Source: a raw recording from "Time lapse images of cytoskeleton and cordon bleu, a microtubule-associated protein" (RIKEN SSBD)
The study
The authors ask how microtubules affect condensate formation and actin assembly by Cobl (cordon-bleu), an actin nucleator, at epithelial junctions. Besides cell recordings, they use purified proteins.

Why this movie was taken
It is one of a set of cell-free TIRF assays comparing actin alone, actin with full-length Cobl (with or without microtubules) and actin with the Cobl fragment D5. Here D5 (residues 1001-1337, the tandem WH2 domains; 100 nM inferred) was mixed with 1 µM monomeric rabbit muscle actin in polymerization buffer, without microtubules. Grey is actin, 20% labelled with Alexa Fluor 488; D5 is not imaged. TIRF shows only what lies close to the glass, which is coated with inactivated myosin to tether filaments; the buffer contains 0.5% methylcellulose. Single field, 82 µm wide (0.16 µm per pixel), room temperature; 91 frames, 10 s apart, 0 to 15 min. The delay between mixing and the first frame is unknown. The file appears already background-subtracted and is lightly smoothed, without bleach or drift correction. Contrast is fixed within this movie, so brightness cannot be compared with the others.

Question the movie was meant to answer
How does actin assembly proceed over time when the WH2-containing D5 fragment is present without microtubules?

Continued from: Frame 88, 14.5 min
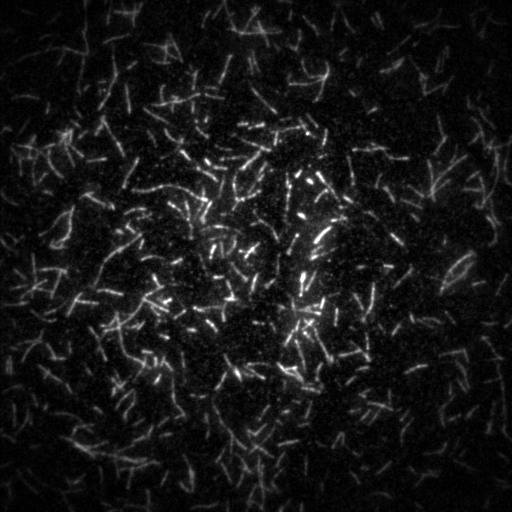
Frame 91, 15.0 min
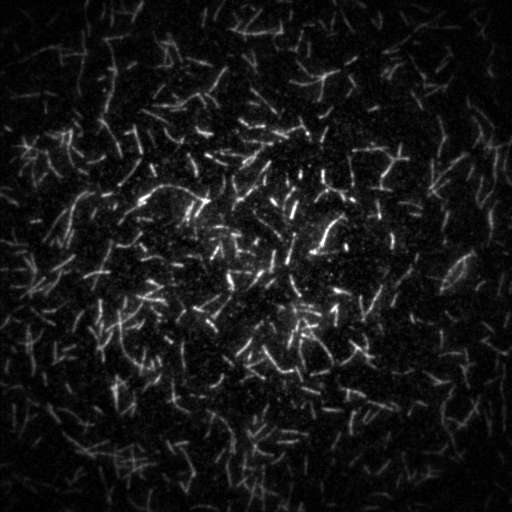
Actin ends the movie as a crowded, constantly exchanging population of mostly short filaments that is still gaining polymer: total filament length rises by about 6% in this last 30 s. The long arch bows back from its shallow S while its inner end stays anchored and its length stays near 12 µm, again behaving like one flexible filament and supporting annealing. Its free end now meets bright rods and a dimmer neighbour, a new contact made by swinging rather than growth. Right of centre, separate bright rods line up into a curve, straighten, then bend again within 30 s, while a hook in the lower chain lasts about 10 s. The comb and the narrow loop toward the right edge persist, so weak D5 crosslinks remain possible beside tethering.

Overall, separate filaments multiplied mainly between 3 and 9 min. After that they merged into touching groups, so the number of separate objects levelled near 220, but total filament length almost doubled between 8.7 and 15.0 min without a plateau. Individual filaments lengthened slowly or not at all, so continued nucleation and capture probably supply most of the gain; comparison with actin alone is needed to isolate D5's effect.

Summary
Purified actin polymerizes with D5, whose WH2 motifs bind monomers, while inactive myosin captures filaments at the glass and methylcellulose crowds them. At 0 min actin shows no clear filaments. Candidates appear at 2.0 min, about 65 filaments by 4.0, about 140 by 6.0, and roughly 225 by 8.7. Many arrive already 2 µm or longer, so the rise combines nucleation with capture. A few stationary filaments lengthen at 0.4–0.6 µm per minute, but many hardly lengthen, and most single filaments stay at 2–3 µm.

There is no plateau. From about 9 min filaments touch and merge, so separate objects level off near 220, yet total filament length almost doubles between 8.7 and 15.0 min, at a rate only about a third slower than before. Meanwhile filaments land, pivot, release and meet end to end or side by side. Most contacts fail within seconds; some, notably the arch, the comb and the pair toward the right edge, last minutes. No clear branching was seen.

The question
With D5 and no microtubules, actin assembles after a sparse start: slowly until about 3 min, quickly to about 9 min, then somewhat more slowly with extensive rearrangement. The frames at 0.0, 4.0, 8.7 and 15.0 min show this course.

The two actin-alone movies, measured the same way, give about 95 and 30 separate objects at 8.7 min and roughly 40% and 15% of D5's total filament length at 15.0 min. Their polymer gathers into fewer, thicker bundles. Full-length Cobl without microtubules reaches a total similar to D5's at 8.7 and 15.0 min, although it has fewer filaments at 4.0; adding microtubules to it gives more, earlier. D5 therefore probably increases the number of filaments, consistent with nucleation. A WH2 fragment of Cobl can also sever filaments [PMC4559358], which could raise the number too. Each condition is a single field, or two for actin alone, the controls differ from each other, the mixing delays are unknown, and capture distorts every count, so repeats are needed.

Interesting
1. Some sites keep their filaments for minutes. The comb lies where a filament landed by 4.0 min and was joined by a second at 7.3, and the pair toward the right edge holds its site from about 9.8 min. Actin alone bundles even more strongly, and methylcellulose above 0.2% bundles actin by itself in concentrated solutions [PMC2443286], so D5 crosslinks are not needed. Strong tethers probably seed these groups. Test by varying myosin and methylcellulose and imaging labelled D5.

2. Stationary filaments lengthen slowly or stall. Those in the actin-alone movies are slow too, typically about 0.2 µm per minute, so D5 is not required; limited active actin, tethering or bleaching may contribute. A modest extra slowing by D5 is possible, with low confidence. Test on preformed seeds with D5 titration.

3. The arch, built from joined filaments around 11–12 min, later bends as one while one end stays anchored. This could be annealing, with moderate confidence; overlap is the alternative. Test by mixing two differently labelled filament populations, with and without D5, and looking for stable alternating segments.

